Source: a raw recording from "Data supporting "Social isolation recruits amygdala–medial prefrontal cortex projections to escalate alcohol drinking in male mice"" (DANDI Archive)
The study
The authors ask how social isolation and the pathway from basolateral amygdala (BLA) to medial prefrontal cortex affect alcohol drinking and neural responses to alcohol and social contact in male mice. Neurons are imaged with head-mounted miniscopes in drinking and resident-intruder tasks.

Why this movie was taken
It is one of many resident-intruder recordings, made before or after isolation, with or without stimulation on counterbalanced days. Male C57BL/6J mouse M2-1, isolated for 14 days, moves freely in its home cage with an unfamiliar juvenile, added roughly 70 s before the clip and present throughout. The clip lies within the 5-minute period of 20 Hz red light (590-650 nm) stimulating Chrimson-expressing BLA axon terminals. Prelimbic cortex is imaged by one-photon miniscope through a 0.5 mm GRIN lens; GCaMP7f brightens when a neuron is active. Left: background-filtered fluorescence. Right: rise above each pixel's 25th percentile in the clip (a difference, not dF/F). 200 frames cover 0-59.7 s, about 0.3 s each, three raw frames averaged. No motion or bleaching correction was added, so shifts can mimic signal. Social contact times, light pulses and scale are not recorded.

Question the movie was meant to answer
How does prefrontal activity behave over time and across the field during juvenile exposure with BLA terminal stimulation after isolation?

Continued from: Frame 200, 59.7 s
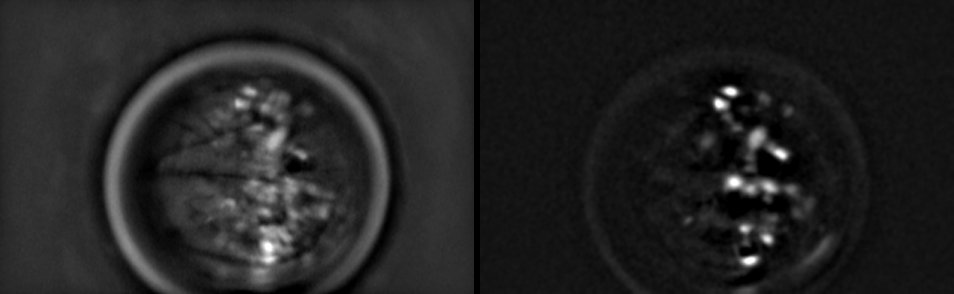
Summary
Prelimbic neurons combine BLA, local recurrent and probably social and arousal inputs, and GCaMP7f brightens as calcium enters firing cells. Under continuing BLA terminal stimulation, with a juvenile present, activity passed between small, changing sets of cells. Each event was typically a rise over about two seconds and then a slow fade, with half the signal lost in about 4 s, so the rises mark firing better than the tails. About ten sources were visible at 0 s. A mid-field group took over at 10.5-12.6 s and wound down together by 17.7 s. One lower neuron fired an unusually large burst, peaked at about 21.3 s and declined to 57% by 27.6 s while neighbours were quiet. Two neurons dominated at 33.6-34.8 s before activity widened by 38.1 s. An upper-right cell climbed for nearly six seconds to 45.0 s, the clearest case of sustained firing, then a site just below and to its left led at 50.1-53.7 s. By 59.7 s upper cells, a mid-field row and low cells were active together. Tissue movement was small beside a cell's width and explains few of the compact rises, but it distorts shapes, vessels and dark gaps.

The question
The movie answers this partly. It clearly shows sparse, uneven activity that turns over within seconds instead of a uniform, steady response. Most firing lies in a central band, and sources were about twice as numerous at 50.4 and 59.7 s as at 20.1 s. The same mouse and field recorded without light show a similar number of onsets, similar turnover and the same slow fades, so none of these needs BLA stimulation. The late growth is not a consistent effect of light either: activity also grew for most of the no-light session before falling, and it declined in two other stimulated mice. In slices, BLA axons excite prelimbic cells and evoke feedforward inhibition that could prevent firing (PMC9803354), but this clip cannot show either. Without contact times, light pulses, light-off frames in the same session or pre-isolation recordings of this mouse, it cannot say what BLA drive, the juvenile or isolation contributes.

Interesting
1. Close neighbours seem to trade activity, as at 28.2-31.5 s and 38.1-43.8 s. Across the clip, however, neighbours' onsets avoid each other no more than chance, and the weak opposition in brightness could come from background filtering, which darkens the ring around a bright cell. Local competition through interneurons therefore remains a guess. Source extraction from unfiltered data and interneuron silencing would test it.

2. The fades last seconds, although GCaMP7f clears far faster in other neurons and slows only modestly with more spikes (PMC12045362). Either firing tapers in a similar way in many cells, or calcium clears slowly here, perhaps because of strong indicator expression. I cannot separate these; the same fades without light argue against BLA drive as the cause. Electrical recording from imaged cells, or spike inference calibrated for this preparation, would decide.

3. The strongest activity moves from lower to upper cells between 34.8 and 50.4 s, with both regions active at 59.7 s. This could mark a behavioural switch between ensembles. My confidence is low: activity also leaned upward around 10-15 s, and the no-light session wanders similarly. Repeated, contact-aligned sessions with a focus reference would show whether it recurs.

